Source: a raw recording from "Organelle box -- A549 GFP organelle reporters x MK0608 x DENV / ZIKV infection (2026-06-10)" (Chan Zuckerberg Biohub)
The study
Live A549 human lung adenocarcinoma cells carrying a GFP organelle marker and an mCherry virus reporter are imaged with or without infection, and with the viral replication inhibitor MK-0608 (30 uM) or its solvent DMSO. Nobody chose this recording for what it shows.

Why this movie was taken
It is the dengue virus plus DMSO (vehicle) arm; companion wells are uninfected or drug-treated. Top left: GFP-SEC61B, an endoplasmic reticulum marker (maximum projection, which may not span the whole cell depth). Top right: label-free phase, one plane. Bottom left: mCherry pAL40, a dengue infection sensor whose location is meant to report viral protease activity (general knowledge). Bottom right: merge, GFP green, mCherry magenta. Spinning-disk confocal, 0.352 µm per pixel. Only 4 frames, at 0, 6, 12 and 18 h after the first; virus was added a few hours before filming, dose not given. Cells can move, divide or detach unseen between frames. Fixed contrast, gamma 0.7; bright parts can saturate. No bleaching, drift or focus correction. The virtual-stain channels are not shown.

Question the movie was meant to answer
Do the endoplasmic reticulum marker, the sensor's distribution and the cells' appearance change over 18 h in this condition, and in which cells?

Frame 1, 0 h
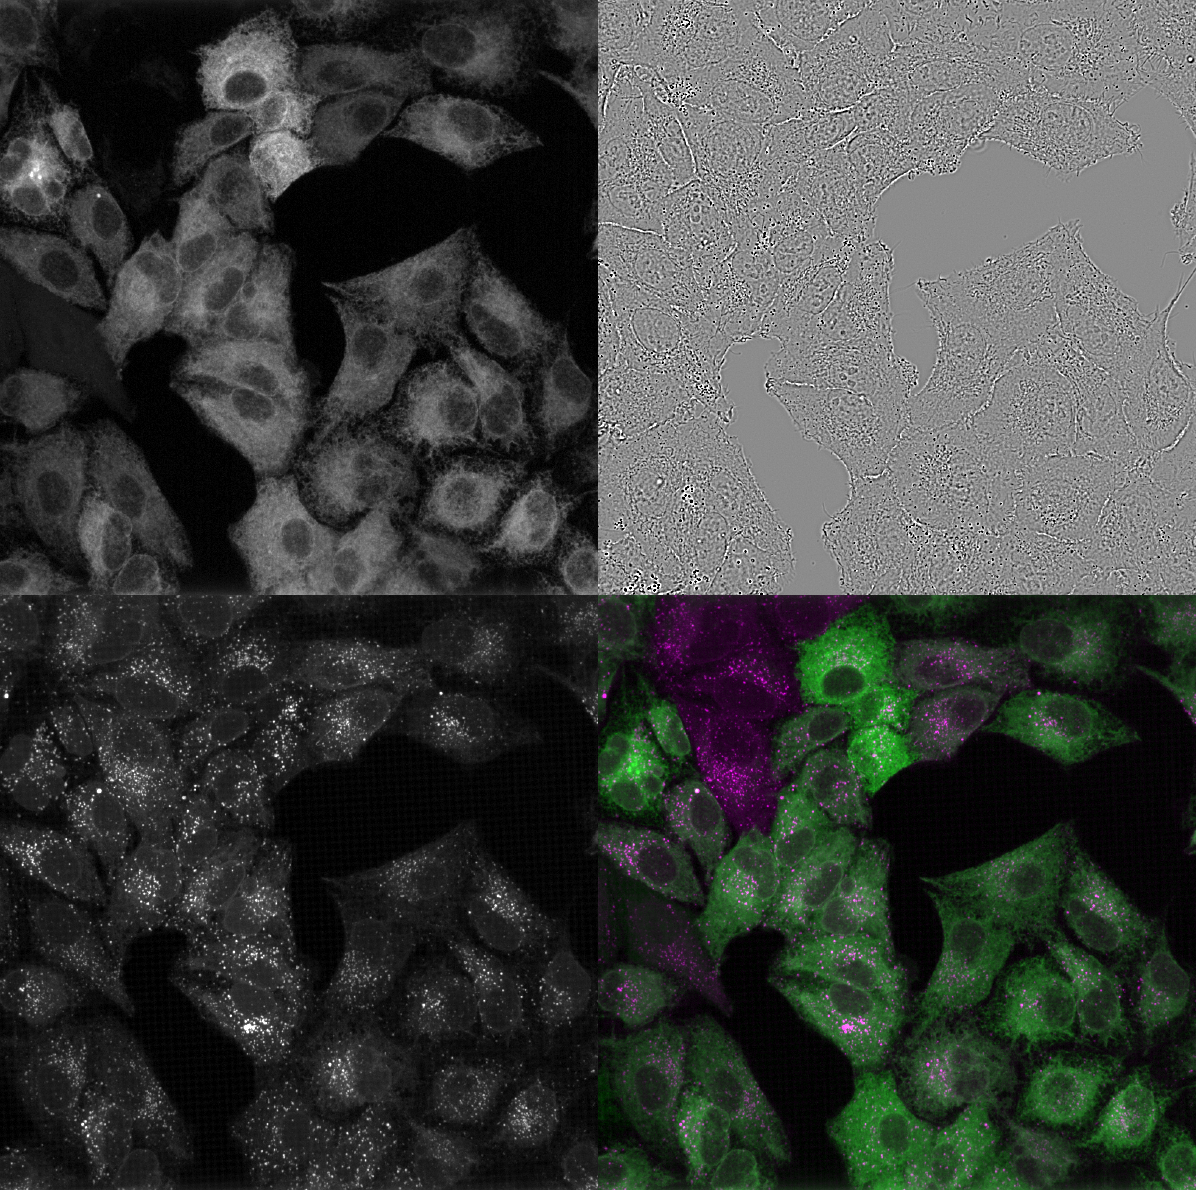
These A549 lung epithelial cells are a few hours into dengue exposure, and no cell yet shows clear sensor release. SEC61B is part of the ER translocon, so GFP-SEC61B traces the ER, from the nuclear envelope through dense perinuclear membrane to a lacy periphery. Dengue is known to translate its polyprotein at this membrane, cut it with the NS2B3 protease and remodel the ER into replication compartments. Sensors of this type usually hold mCherry at the ER until the protease frees it to enter the nucleus; pAL40 probably works similarly. With DMSO, replication is not blocked, so the test is which cells change over 18 h.

For now, nuclei are no brighter than their cytoplasm in mCherry, and faint nuclear rims fit an ER-held sensor. The many perinuclear puncta are probably mCherry in lysosomes, which resists degradation, rather than viral structures. Marker expression varies: a group of cells near the top carries sensor but almost no GFP, while a few neighbours are very bright, so brightness alone cannot identify infection. One cell at the left has bright juxtanuclear ER clumps, possibly from overexpression or early remodelling. Phase shows flat, spread cells in a sheet with open gaps and no widespread rounding.

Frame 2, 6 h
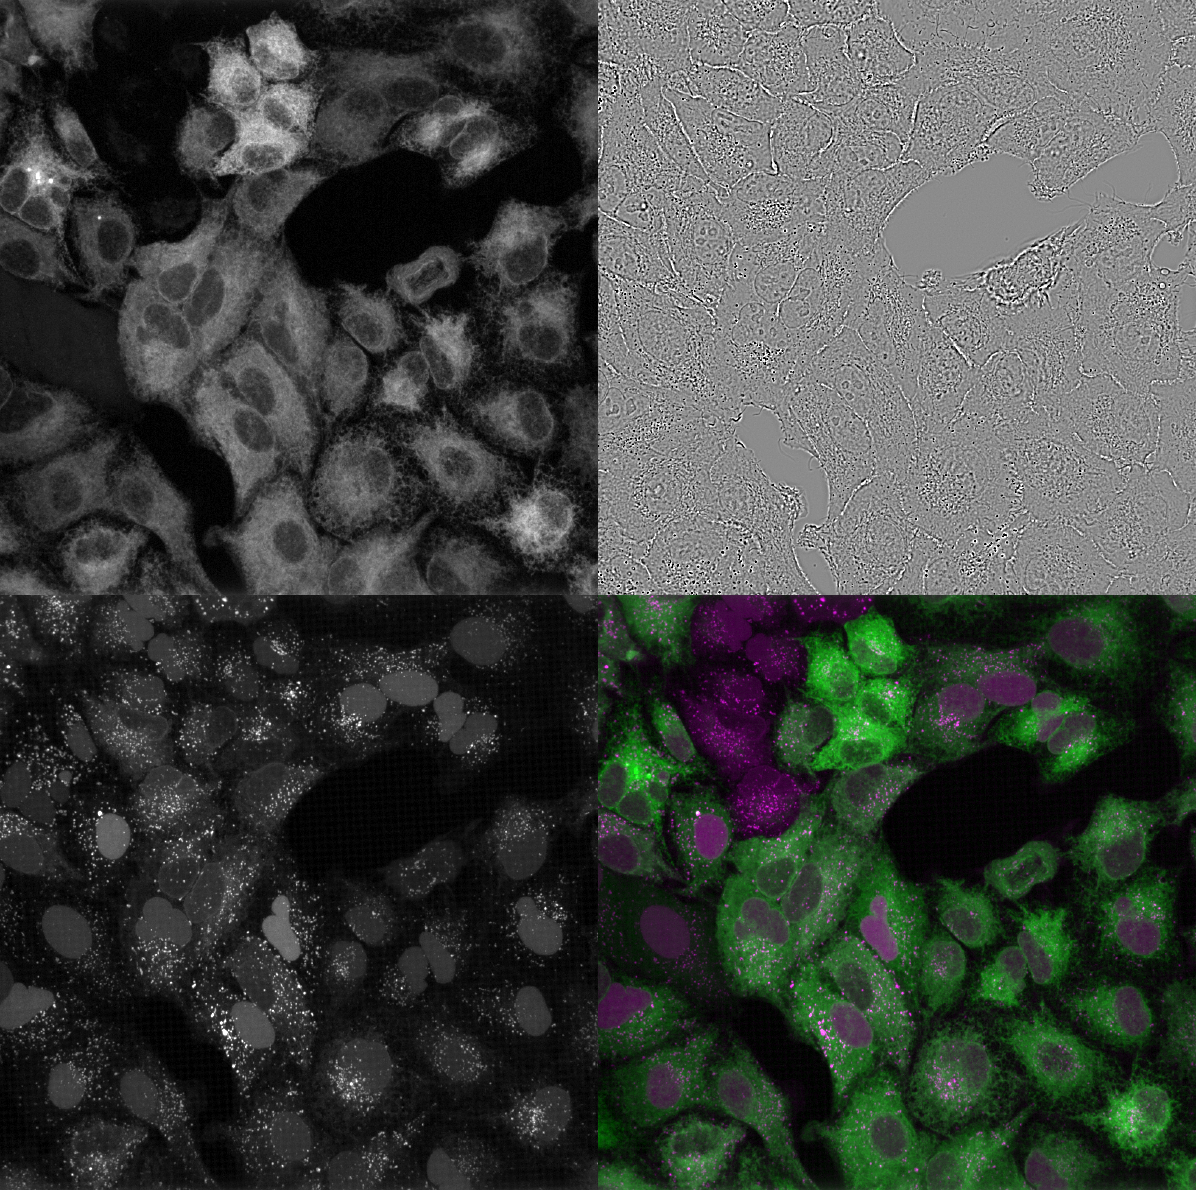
Over these six hours many cells have probably begun producing active dengue protease: mCherry now fills their nuclei, where none stood out before. If pAL40 works as assumed, NS2B3 at the ER cuts the sensor and the freed fragment is imported and retained. Nuclear signal ranges from faint to strong, consistent with uneven timing or virus dose. It appears even in a large cell with hardly any GFP-SEC61B, while the brightest GFP cluster shows little, so release does not track marker level. Two uninfected DMSO fields show no such filling at the same time, so leakage independent of infection is unlikely.

The ER has mostly not reorganised in step: the strongest positive cells keep ordinary reticular ER and clear nuclear rims. A possible early exception lies at the upper edge of the gap, where two touching, positive nuclei have dense ER packed against them. The cell with ER clumps persists with only weak nuclear mCherry, little above its level at the start, which weakens early remodelling as its explanation.

The population remains healthy. Cells have spread into the gaps, and one rounded cell at a gap edge, with ER surrounding a narrow central exclusion, is probably in mitosis. Small paired cells nearby are probably recent daughters.

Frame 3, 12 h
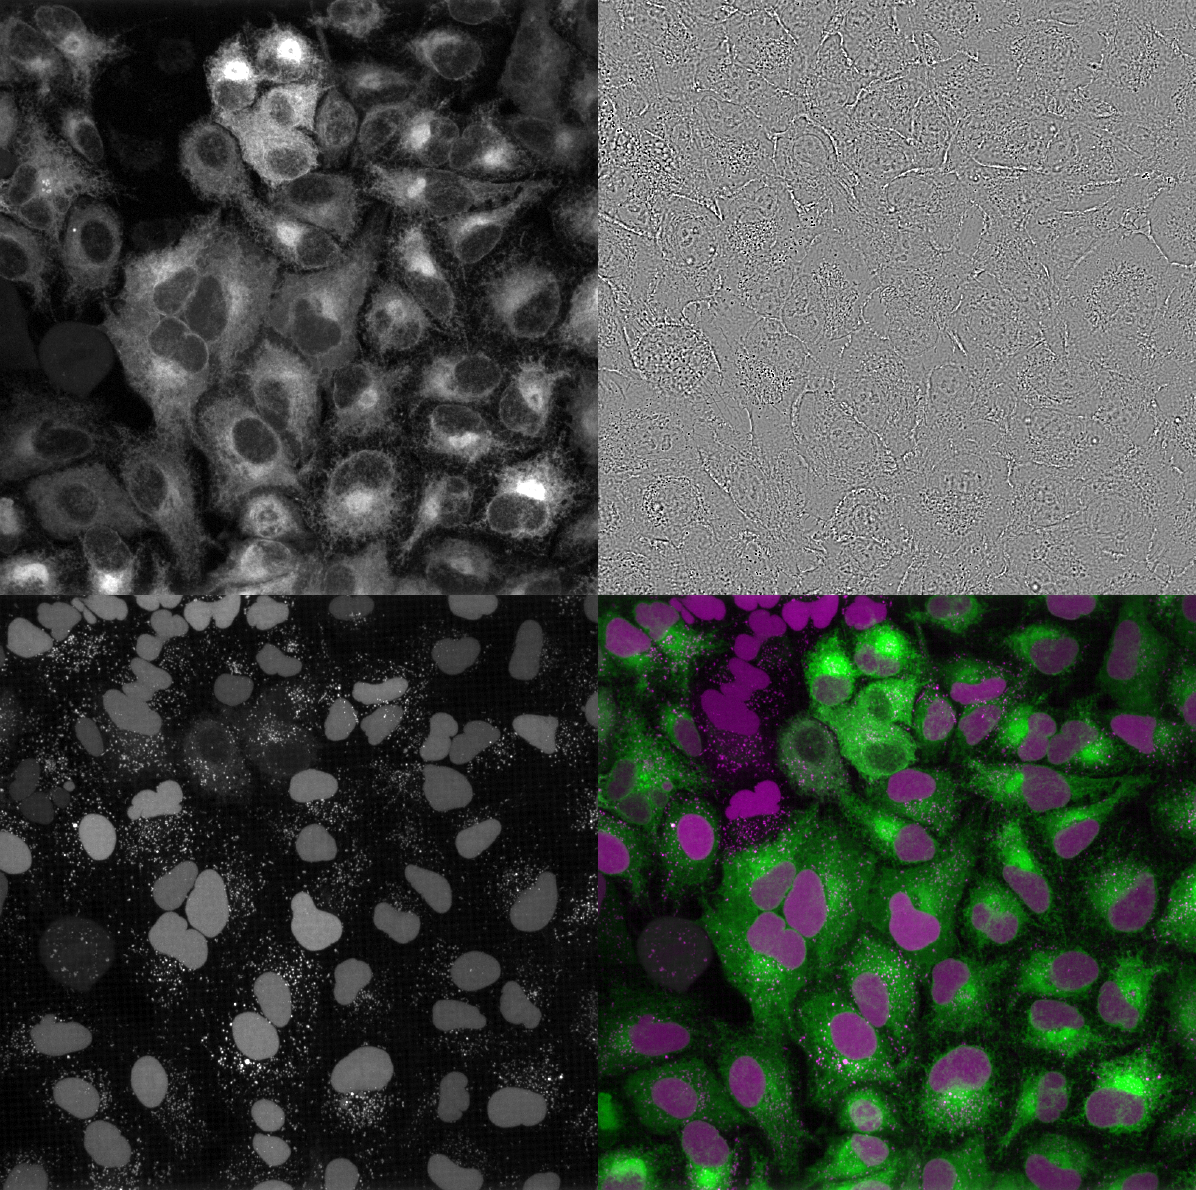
Viral protease activity has probably spread to nearly every cell here, and the ER is now reorganising behind it. Most nuclei are filled with mCherry while their surrounding cytoplasm has dimmed to puncta, as expected if NS2B3 cuts the sensor faster than intact sensor is replaced. The GFP-poor group has also converted, and several of its nuclei are lobed. A few cells in and beside the brightest GFP cluster still hold cytoplasmic mCherry around darker nuclei, which argues against uniform leakage with time.

In many positive cells, GFP-SEC61B has gathered into a dense mass on one side of the nucleus, often against an indented nuclear edge. Dengue and Zika are known to concentrate host ER into large perinuclear replication compartments [PMC10754076], which this resembles. Crowding alone is a poor explanation, because equally closed uninfected fields keep their ER spread at this time. The two responses are not proportional: two bright-cluster cells have very compact ER but only low-to-average nuclear mCherry, while large, strongly positive cells keep spread ER.

Cells have filled the gaps, so monolayer growth continues. The large GFP-poor cell at the left, probably the one positive at 6 h, has rounded with mCherry diffuse throughout, suggesting mitosis with an open nuclear envelope, or early death.

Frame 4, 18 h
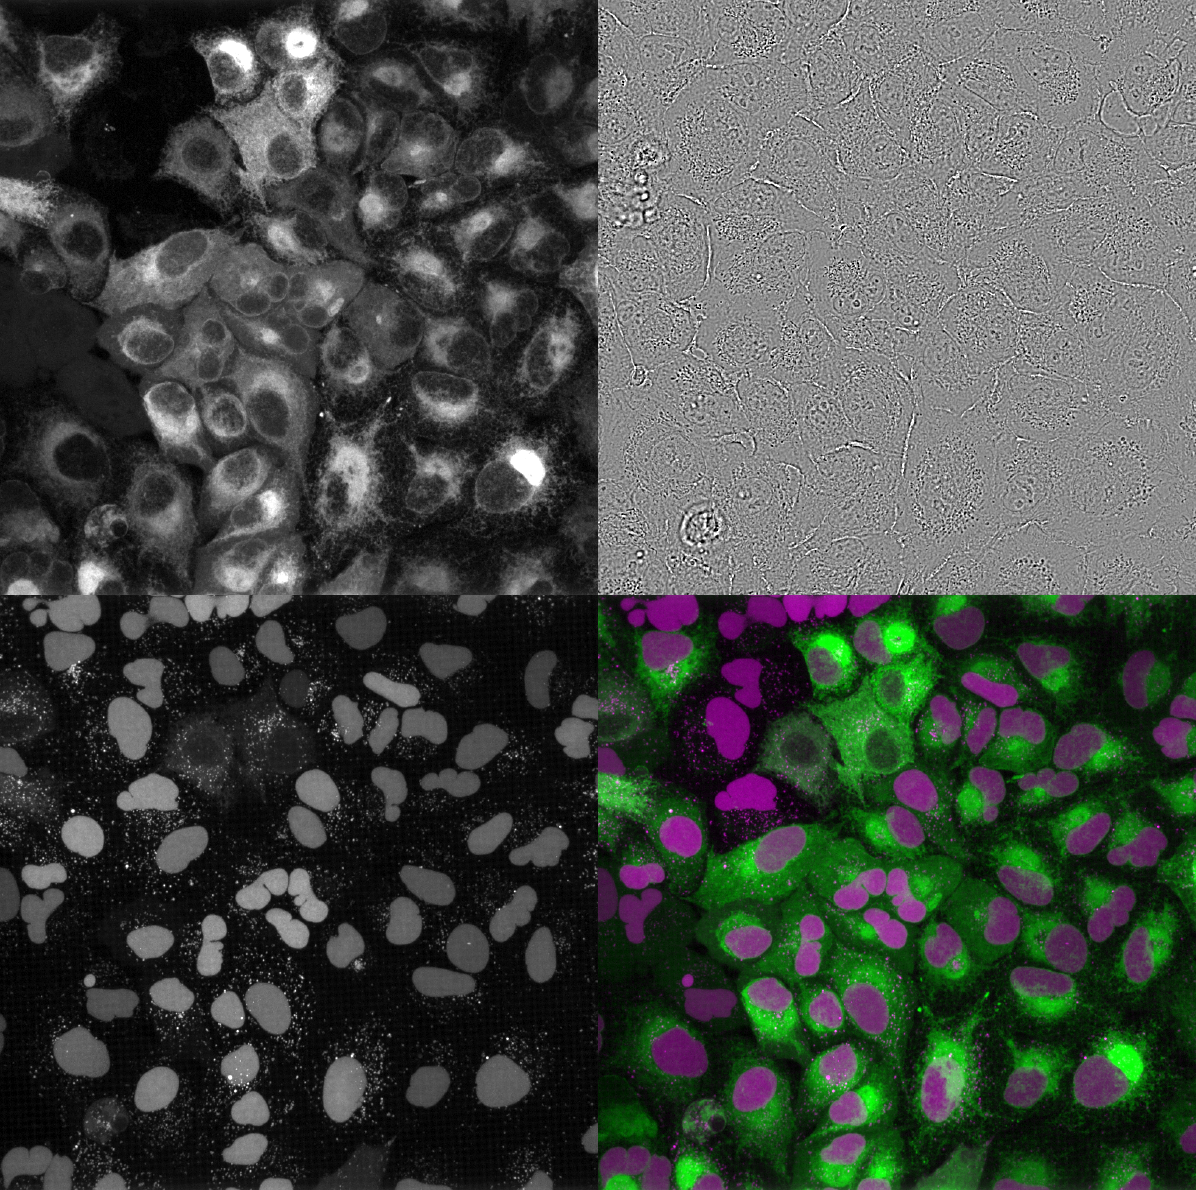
Infection has probably moved into its late phase, with sensor release nearly complete and the ER consolidating beside the nucleus. In the brightest GFP cluster, the two upper cells combine nuclear mCherry with compact ER, one mass clearly ring-shaped. A third bright cell has begun release: its nucleus now stands slightly above a dimmed cytoplasm while its ER is still spread. Two holdouts, one bright and one dimmer in GFP, keep darker nuclei, cytoplasmic mCherry and spread ER. This contrast between neighbours links ER collapse to infection better than to overexpression, and uninfected fields, just as crowded by now, show neither nuclear filling nor such widespread masses. Elsewhere the link stays loose: some positive cells keep spread ER, while one at the lower right has packed its ER into a dense cap.

More nuclei are now lobed or fragmented, especially in the central group. Faulty mitosis or indentation by compact ER could cause this; nuclei are lobed about as often in drug-treated infected fields with little ER compaction, so ER pressure is at most part of it. A GFP-poor cell now lies flat where the rounded cell was, with one dim, notched nucleus and a detached fragment, so an imperfect mitosis is more likely than death.

Death remains sporadic: one vacuolated, refractile cell near the bottom left has lost ordered ER and holds only dim, diffuse mCherry, and a patch of refractile droplets at the left edge may mark another.

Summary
Dengue builds its replication machinery on the ER of these A549 cells. GFP-SEC61B traces that membrane. The mCherry sensor, if it works as assumed, stays outside the nucleus until NS2B3 protease cuts it and a fragment enters; a published ER-anchored sensor works this way [PMC9640912].

At 0 h, no nucleus stood out in mCherry, and SEC61B showed ordinary reticular ER with clear nuclear rims. By 6 h, many nuclei had filled to differing degrees while nearly all ER still looked normal, so sensor release generally preceded visible ER change. By 12 h, most nuclei were bright over dimmed cytoplasm, and many cells had drawn ER into a dense mass beside an often indented nucleus. By 18 h, release was nearly complete and some masses formed caps or a ring, although other positive cells kept spread ER.

Meanwhile the cells closed the gaps in their sheet by 12 h and probably continued dividing. Clear damage was rare, so within this window widespread sensor release did not mean widespread death.

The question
All three readouts changed. Sensor relocation is clearest: absent at 0 h, present in many cells at 6 h, and in nearly all at 12 and 18 h, including GFP-poor cells. Two neighbours in and beside the brightest GFP cluster retained the original pattern at 18 h, as did a few cells elsewhere. ER compaction appeared in many positive cells at 12 and 18 h, but not all. Phase showed gap closure, then one clearly damaged cell and a patch of refractile droplets at 18 h.

Companion fields make a dengue cause likely. Two uninfected DMSO fields never filled their nuclei and, though fully crowded, never developed widespread ER masses; a second infected field of this well repeated both changes. In two infected MK-0608 fields, nuclear filling came roughly six hours later and ER compaction stayed slight, so the drug delayed sensor release rather than abolishing it. Fields within a well are not independent replicates, and nothing here stains virus directly. Six-hour intervals leave individual onset times and many cell identities uncertain.

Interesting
1. Neighbouring cells resisted sensor release through 18 h, with spread ER. They may be related cells that escaped infection, mounted antiviral defence or carry poorly cleaved sensor. A third cell beside them began release only between 12 and 18 h, so some may simply be late. The pattern is clear; the cause is unknown. Lineage tracking, then NS3 or double-stranded RNA staining, would separate these.

2. ER compaction depends on more than sensor release. Strongly positive cells can keep spread ER, moderately positive ones can have the densest masses, and drug-treated cells release sensor by 18 h with little compaction. Compaction may need sustained viral RNA or protein synthesis, beyond the protease needed for release, or simply follow it after a delay; this is a guess. Dengue and Zika are known to concentrate ER into perinuclear replication compartments [PMC10754076]. Imaging ER with double-stranded RNA over a longer drug-treated series would test it. The mCherry puncta also became finer and dimmer, but a similar fading in uninfected cells means it need not reflect infection.

3. Lobed or multiple nuclei became conspicuous by 12 to 18 h, particularly in the central and GFP-poor cells, though one multinucleate cell was present from the start. Failed mitosis or deformation by compact ER could explain them. Similar frequencies in drug-treated fields, where ER compaction is slight, argue against ER pressure as the main cause. An infection effect is uncertain. Ten-minute imaging of labelled histone and lamin, with and without virus or MK-0608, would distinguish these.

